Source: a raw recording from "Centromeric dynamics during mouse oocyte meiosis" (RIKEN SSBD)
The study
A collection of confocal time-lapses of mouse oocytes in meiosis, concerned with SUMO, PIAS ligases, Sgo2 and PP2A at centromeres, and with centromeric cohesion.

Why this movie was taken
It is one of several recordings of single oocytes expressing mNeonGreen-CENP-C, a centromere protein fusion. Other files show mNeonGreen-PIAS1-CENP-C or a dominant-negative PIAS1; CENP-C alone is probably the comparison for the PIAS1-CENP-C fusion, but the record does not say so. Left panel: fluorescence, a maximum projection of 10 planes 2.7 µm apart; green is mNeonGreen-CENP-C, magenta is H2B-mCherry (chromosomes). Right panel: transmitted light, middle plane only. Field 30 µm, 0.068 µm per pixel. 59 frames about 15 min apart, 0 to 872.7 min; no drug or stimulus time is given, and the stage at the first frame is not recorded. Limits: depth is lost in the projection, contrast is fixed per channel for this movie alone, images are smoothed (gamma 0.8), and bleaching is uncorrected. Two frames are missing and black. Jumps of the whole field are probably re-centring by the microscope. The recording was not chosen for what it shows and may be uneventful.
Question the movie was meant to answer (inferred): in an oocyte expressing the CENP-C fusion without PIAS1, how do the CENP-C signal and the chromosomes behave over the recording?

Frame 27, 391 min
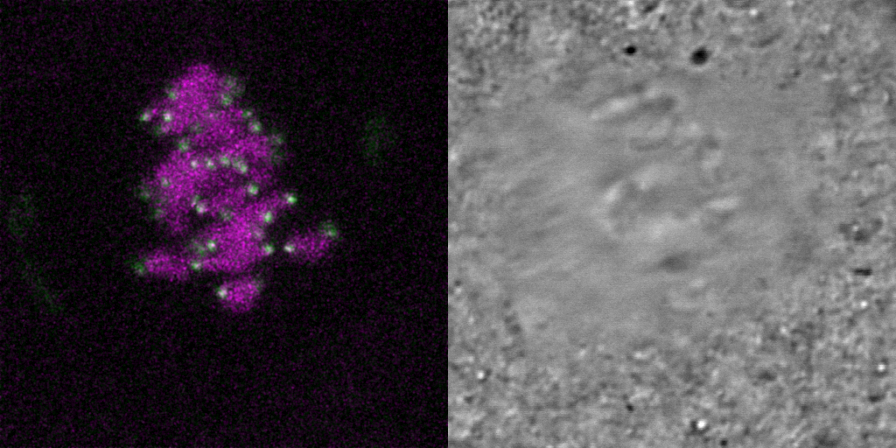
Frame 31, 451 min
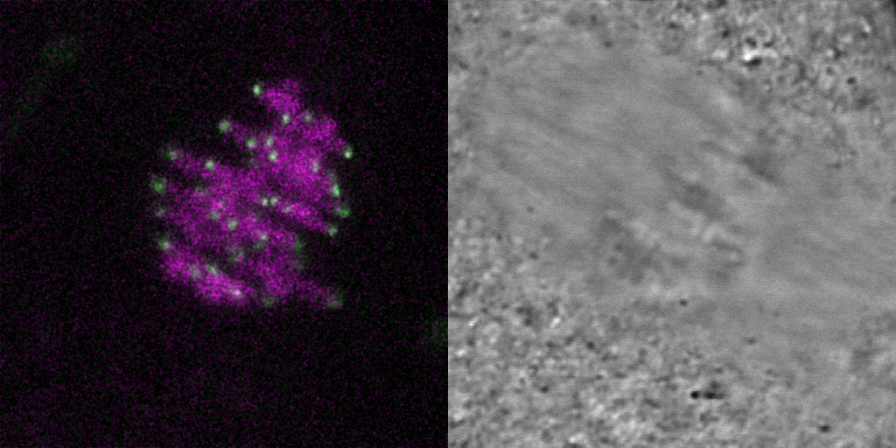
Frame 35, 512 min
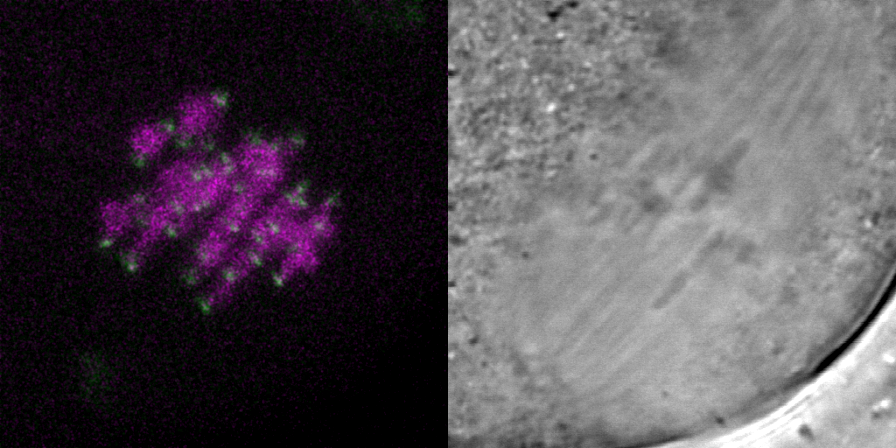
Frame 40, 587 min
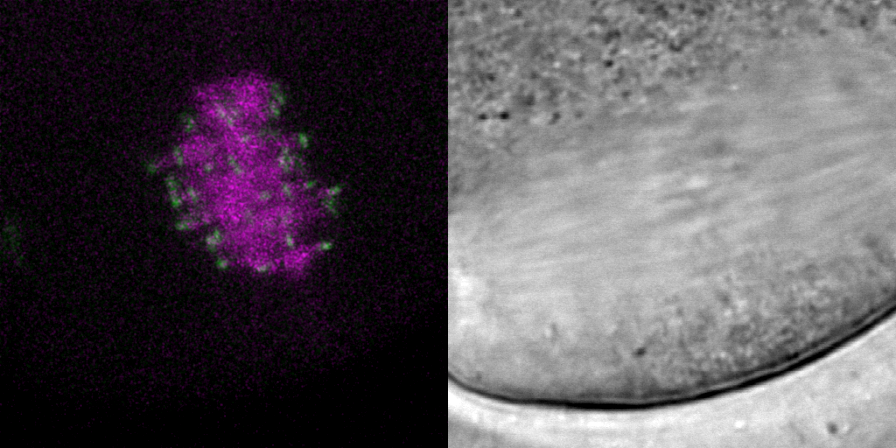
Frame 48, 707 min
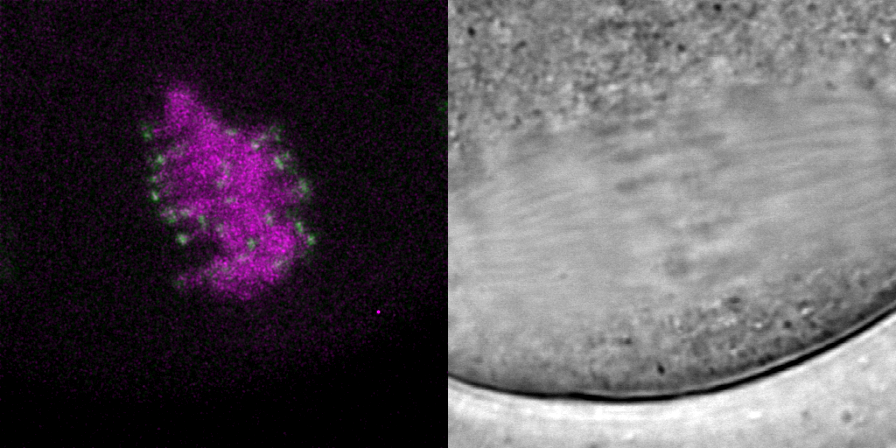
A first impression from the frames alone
The oocyte holds metaphase I for hours with a well-ordered plate under apparent tension. Seen: CENP-C lines both poleward faces from about 587-617 min, and H2B stays continuous between them to 873 min. No two chromosome groups form and no polar body is visible, about 13.5 h after envelope breakdown. The notes record that other oocytes with the same fusion divided by about 381-451 min; those movies are not shown here. Known: the checkpoint in mouse oocytes tolerates some misaligned bivalents, so an ordered plate that does not enter anaphase is informative. Inference: either a few attachments keep signalling, as bivalent ends still make excursions of about 3 µm (647-662, 767-797 min), or APC/C or separase activity is low. A lesion of this oocyte or light stress is also possible.

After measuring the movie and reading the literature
One oocyte stalls with neatly aligned chromosomes
One mouse egg cell lined up its chromosome pairs but did not separate them in nearly 14 hours, while all five other egg cells examined divided, and its chromosomes looked no worse aligned than those of two siblings that went on to divide.

What cannot be tested comes first: this record has no checkpoint or securin reporter, no inhibitor and no z-stack, so the cause of the hold is open. Only one oocyte shows it.

The observation itself is confirmed. The envelope breaks down at 45-60 min, a plate exists by 286 min, and from 406 to 873 min the chromosomes are one mass. H2B is not lost, whereas the same measure falls by about a third when sibling L19 divides. CENP-C stays on the outer faces, 4.6-6.8 µm apart with 22-38% of foci central; metaphase II plates of three siblings give 3.0-3.8 µm and 50-58%. The oocyte is thus held in metaphase I for at least 13.6 h. Projection could hide separation in depth, but spindle fibres lie in the image plane, and the two missing frames are isolated. Display smoothing and scaling could not produce the absence of a division.

It repeats in 0 of 5 other movies. Three oocytes with the same fusion, one with PIAS1-CENP-C and one with dominant-negative PIAS1 all divide, two of them recorded on the same date.

The first reader suggested that residual excursions may keep attachments signalling. Two dividing siblings argue against it: their last metaphase plates were 7.2-7.7 µm wide, against 6.2-7.7 µm here early and 5.5-6.8 µm late, and the order of the medians holds at three thresholds. Measurements that count the other way must be stated. Early ranges overlap with those siblings, one early frame reaches 8.5 µm, one sibling frame only 5.9 µm, early CENP-C separation is slightly lower here, and late narrowing may be compaction. The safe claim is that alignment was no worse than in two siblings that divided, not that it was better or that attachments were sound. Bivalents were off the plate at 271, 316 and 391 min, so checkpoint signalling remains a rival to weak APC/C or separase, and injury cannot be excluded.

The nearest opened paper is PMC6770151: 12% of its untreated controls did not extrude a polar body, and its drug-held oocytes stay in metaphase I with MAD1 gone. At a 12% rate, one failure among six oocytes is unremarkable (54%). PMC3220673 and PMC3898714 give opposing views of how strongly few chromosomes signal. The record has no results and the source paper was not accessible. This is a real, probably sporadic arrest of a known kind; what remains new is one more case.

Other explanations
Immediate causes (these lie within or beside the sporadic explanation; the percentages are judgement, not measurement):
1. APC/C, securin/cyclin B1 or separase failure with checkpoint silenced, about 40%. For: proTAME-held oocytes lose MAD1 from kinetochores yet stay in metaphase I (PMC6770151); alignment no worse than in two dividing siblings. Against: no reporter, nothing in this movie shows a silent checkpoint.
2. Checkpoint still signalling, about 35%. For: bivalents off the plate at 271, 316 and 391 min; spindle turning and plate loosening at 497-557 min; a single bivalent can keep the checkpoint active for hours (PMC3220673); attachment is not visible. Against: two siblings divided with similar or larger excursions; PMC3898714 says a few misaligned chromosomes signal weakly.
3. Injury, light or injection dose, about 20%. For: single event in an injected, imaged cell. Against: the spindle persists and reaches the cortex; two same-date oocytes divide.
4. Effect of the CENP-C fusion, about 5%. Against: 3 of 4 with it divide. A dose effect is not excluded.
5. Hidden division or metaphase II, under 2%. Against: H2B integral, CENP-C position and in-plane spindle.

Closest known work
Nearest opened: PMC6770151. Same: mouse oocytes held in metaphase I; 12% of untreated controls do not extrude a polar body. Differs: the studied hold is by proTAME, with altered spindles; the non-dividing controls are not described. What is left as new: only one further case with sibling comparison.
PMC3220673 (opened): one bivalent keeps the checkpoint active; halved oocytes, hours of delay.
PMC3898714 (opened): univalents arrest, a few misaligned chromosomes signal weakly. Its references list Lane, Yun and Jones 2012 (not opened; title says APC timing is predicted by attachment but not by bivalent alignment or tension), a lead to the same principle.
PMC2082075 (opened): controls extrude polar bodies 7.5-9.5 h after breakdown, another strain; this oocyte exceeds the latest by about 4 h.
PMC12457643 (opened): delay or block of anaphase in Kif11-haploinsufficient oocytes, with spindles that fail to elongate; the spindle here is elongated.

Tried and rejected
Claim narrowed: 'better ordered than siblings' became 'no worse than two siblings', because early ranges overlap and late narrowing may be compaction. Excursions as the cause: disfavoured, not excluded. Lower stretch as the cause: not supported late (6.0 µm), slightly suggested early (5.0 against 5.4-5.7 µm), in projection and without paired tracking. Hidden division and metaphase II: rejected with positive controls. L30 is not usable for CENP-C separation (fusion not at centromeres) and its plate is wide (9.4 µm) with long bivalents; L2 is seen obliquely; L7 has no frame closer than 60 min before separation. Breakdown time of L19 and L3 precedes their first frame, so durations from breakdown cannot be compared exactly. The drop of CENP-C spot height near 497 min (52 to 43) was not pursued: rotation, depth and bleaching confound it.

